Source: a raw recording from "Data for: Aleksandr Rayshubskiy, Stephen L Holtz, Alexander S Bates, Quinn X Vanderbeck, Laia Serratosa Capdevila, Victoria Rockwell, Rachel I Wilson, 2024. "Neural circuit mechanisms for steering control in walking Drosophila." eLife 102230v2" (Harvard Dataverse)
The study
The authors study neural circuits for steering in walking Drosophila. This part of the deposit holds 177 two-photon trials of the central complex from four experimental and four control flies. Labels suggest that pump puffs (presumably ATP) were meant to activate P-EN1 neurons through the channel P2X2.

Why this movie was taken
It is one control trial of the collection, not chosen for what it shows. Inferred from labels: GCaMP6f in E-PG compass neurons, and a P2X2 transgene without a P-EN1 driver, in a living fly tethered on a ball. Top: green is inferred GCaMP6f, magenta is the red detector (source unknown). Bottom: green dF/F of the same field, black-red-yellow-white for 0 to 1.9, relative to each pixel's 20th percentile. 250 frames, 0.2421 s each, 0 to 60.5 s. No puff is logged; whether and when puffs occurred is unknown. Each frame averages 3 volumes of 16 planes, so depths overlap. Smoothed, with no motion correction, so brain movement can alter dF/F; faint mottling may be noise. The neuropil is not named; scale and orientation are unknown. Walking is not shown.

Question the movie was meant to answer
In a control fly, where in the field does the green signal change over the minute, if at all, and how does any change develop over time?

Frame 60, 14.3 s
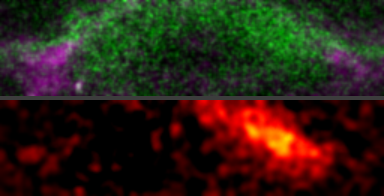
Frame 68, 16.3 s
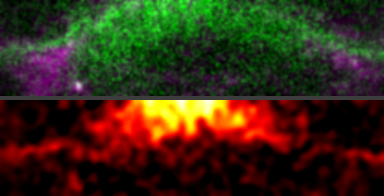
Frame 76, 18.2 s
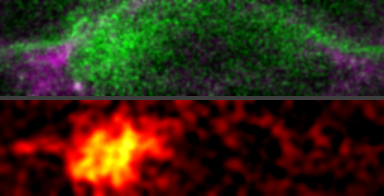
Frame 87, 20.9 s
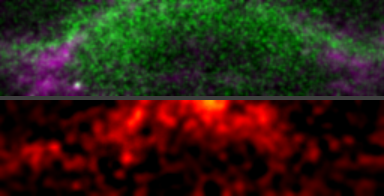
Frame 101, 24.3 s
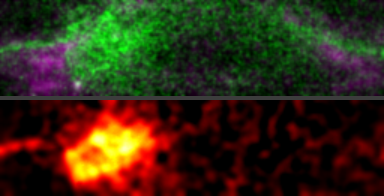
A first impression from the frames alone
Outlying neurite bands follow the bump on one flank and the crown, but are nearly silent when the bump sits on the opposite flank. Seen: the band beside the bright-spot flank lights up clearly when the bump is on that flank or the crown (16.3, 18.2, 19.0, 24.3, 27.5, 30.1, 34.5, 41.3, 60.5 s). The far-side band also rises at 16.3, 27.5 and 60.5 s. With the bump on the opposite flank (6.8, 14.3, 36.2, 46.7, 56.9 s), neither band stands out. Amplitude alone seems insufficient: the band is visible at about 1.4 on the bright-spot flank (34.5 s) but not at about 1.6 on the opposite flank (6.8 s). Established: E-PGs also project to the bridge and gall, so their neurites should carry calcium for any heading. Inference: only some E-PGs may have neurites within the imaged depth, the bands may belong to a subset of wedges, or driver expression may be uneven. The relative strength of the two bands also differs between bright-spot-flank episodes (mainly near-side at 24.3 s, both at 27.5 and 60.5 s), which could hint at wedge-specific sorting.

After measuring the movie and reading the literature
Fly compass cables answer mainly one flank
In four recordings of one fly, thin cables beside the brain's compass brightened in nearly every visit of the heading signal to one flank (left cable 43 of 43, right cable 35 of 43) and almost never for the other flank (0 and 2 of 24), and in the left cable crown visits lit a lower strand; the cause is untested.

Limits first. All firm results come from four trials of one fly; neither other fly gives a clean replicate. Cause was not testable: planes are averaged, walking is absent, single axons are not resolved.

E-PG compass neurons carry a calcium bump round the ellipsoid body and send axons to the bridge and galls. The first reader saw side bands that follow the bump on one flank and crown but not the other flank. That is there. The left band rose in 43 of 43 left-flank visits and 0 of 24 right-flank visits, the right band in 35 of 43 and 2 of 24. It holds at matched absolute bump brightness: left band 0.28-0.35 versus 0.00-0.03, right band 0.14-0.16 versus 0.02-0.08. The far band sharing the preference argues against glow from the bump. Red signal and local shifts do not account for it.

Two measurements weaken the right-band half. Without background removal, right-flank activity carries weights of 0.20-0.35 in the near right bundle, close to the left flank's 0.32-0.37, and one trial's non-negative fit gives a right-flank sector 0.83. Its shift test misses 0.05 in one of four trials.

The left bundle also changes shape. In its outer half the lower strand exceeds the upper in 1 of 43 left-flank visits, 21 of 24 left-crown and 15 of 15 right-crown. Strand position follows bump position in 4 of 4 trials (r -0.62 to -0.80). For right-flank visits it is 20 of 24, but the signal is close to baseline and partly made by the upper strand dipping. Nearer the neuropil, left-crown visits favour the lower strand in just 3 of 24, as if strands diverge outward, which is inference. The right bundle shows no reliable order.

Averaging 16 planes could merge strands from different depths and dim some; it could therefore cause the weak right-flank response, though it would not by itself make strand position track the bump. Smoothing blurs strands rather than separating them.

The connectome has every E-PG in a gall and wedges alternating sides, so even labelling should give signal at all headings. Uneven labelling or depth is the likeliest reason; fly17 is bright on the other side. Brightness alone does not explain the matched comparison.

Nearest paper opened: PMC9477501, which gives odd/even wedge sorting in the gall. What remains new is tract activity against bump position, in one fly. The source paper passages searched do not mention it.

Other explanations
1. Motion or focus: in-plane motion disfavoured (local red shift at most about 0.35 px between groups versus 4-5 px strand shift); axial motion not testable in averaged planes. 7%.
2. Scattered light or blur: disfavoured for the left-flank effect, since the far band agrees (35/43); but it may supply the unsubtracted right-flank weight in the right bundle. 5%.
3. Right-flank bumps too weak to drive axons: disfavoured by dF matching and trial 19 (dF/F at least 1.2 gives 0.05/0.09, only 6 frames). 8%.
4. Heading-specific physiological gating: fly17 leans the other way, but untestable. 5%.
5. Other 60D05-labelled cells in the lower branch: not testable. 10%.
6. Low-bump baseline frames hold a faint left-flank bump: likely, and it exaggerates the right-flank strand shift; it does not explain the positive crown signal (lower strand 0.077 left crown, 0.039 right crown).

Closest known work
Nearest: PMC9477501 (opened), connectome: all E-PGs arborise in the gall, one bridge half per gall, odd/even wedges to dorsal/ventral gall in 90-degree tiles (credited there to Wolff et al. 2015, not available to open). Same: wedge-specific sorting of E-PG gall axons. Left as new: activity in the tract versus bump position, and a crown-versus-flank strand shift, in one fly.
PMC5440168 (opened): E-PG anatomy, 60D05 line, gall imaged during P-EN stimulation; says gall arbors show no stereotyped pattern; no tract signal against bump position in passages read.
PMC6386519 (opened): DM1-DM4 lineages map to medial-lateral bridge glomeruli, a possible basis for strands; no tract order in passages read.
PMC6283239 (opened): catalogue, gall nomenclature only in passages read.
PMC12279373 (opened): source paper.

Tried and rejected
Pooling by neuropil brightness alone: NNLS on dF gives small right-flank weights in the background-subtracted left band, at most 0.34; for the right band they vary, up to 0.83 for the lowest right sector in t09, which speaks against a clean right-band silence. Dark tracts as suppression: percentile baseline bias, redone against low-bump frames. Motion; residual vertical shift still correlates with strand position in the left bundle at up to -0.33 and the right at up to -0.50. Right-bundle strand order: not established. Upper tracts in fly01: movement-contaminated edges. The reader's ratio of near to far band between single episodes: not tested.

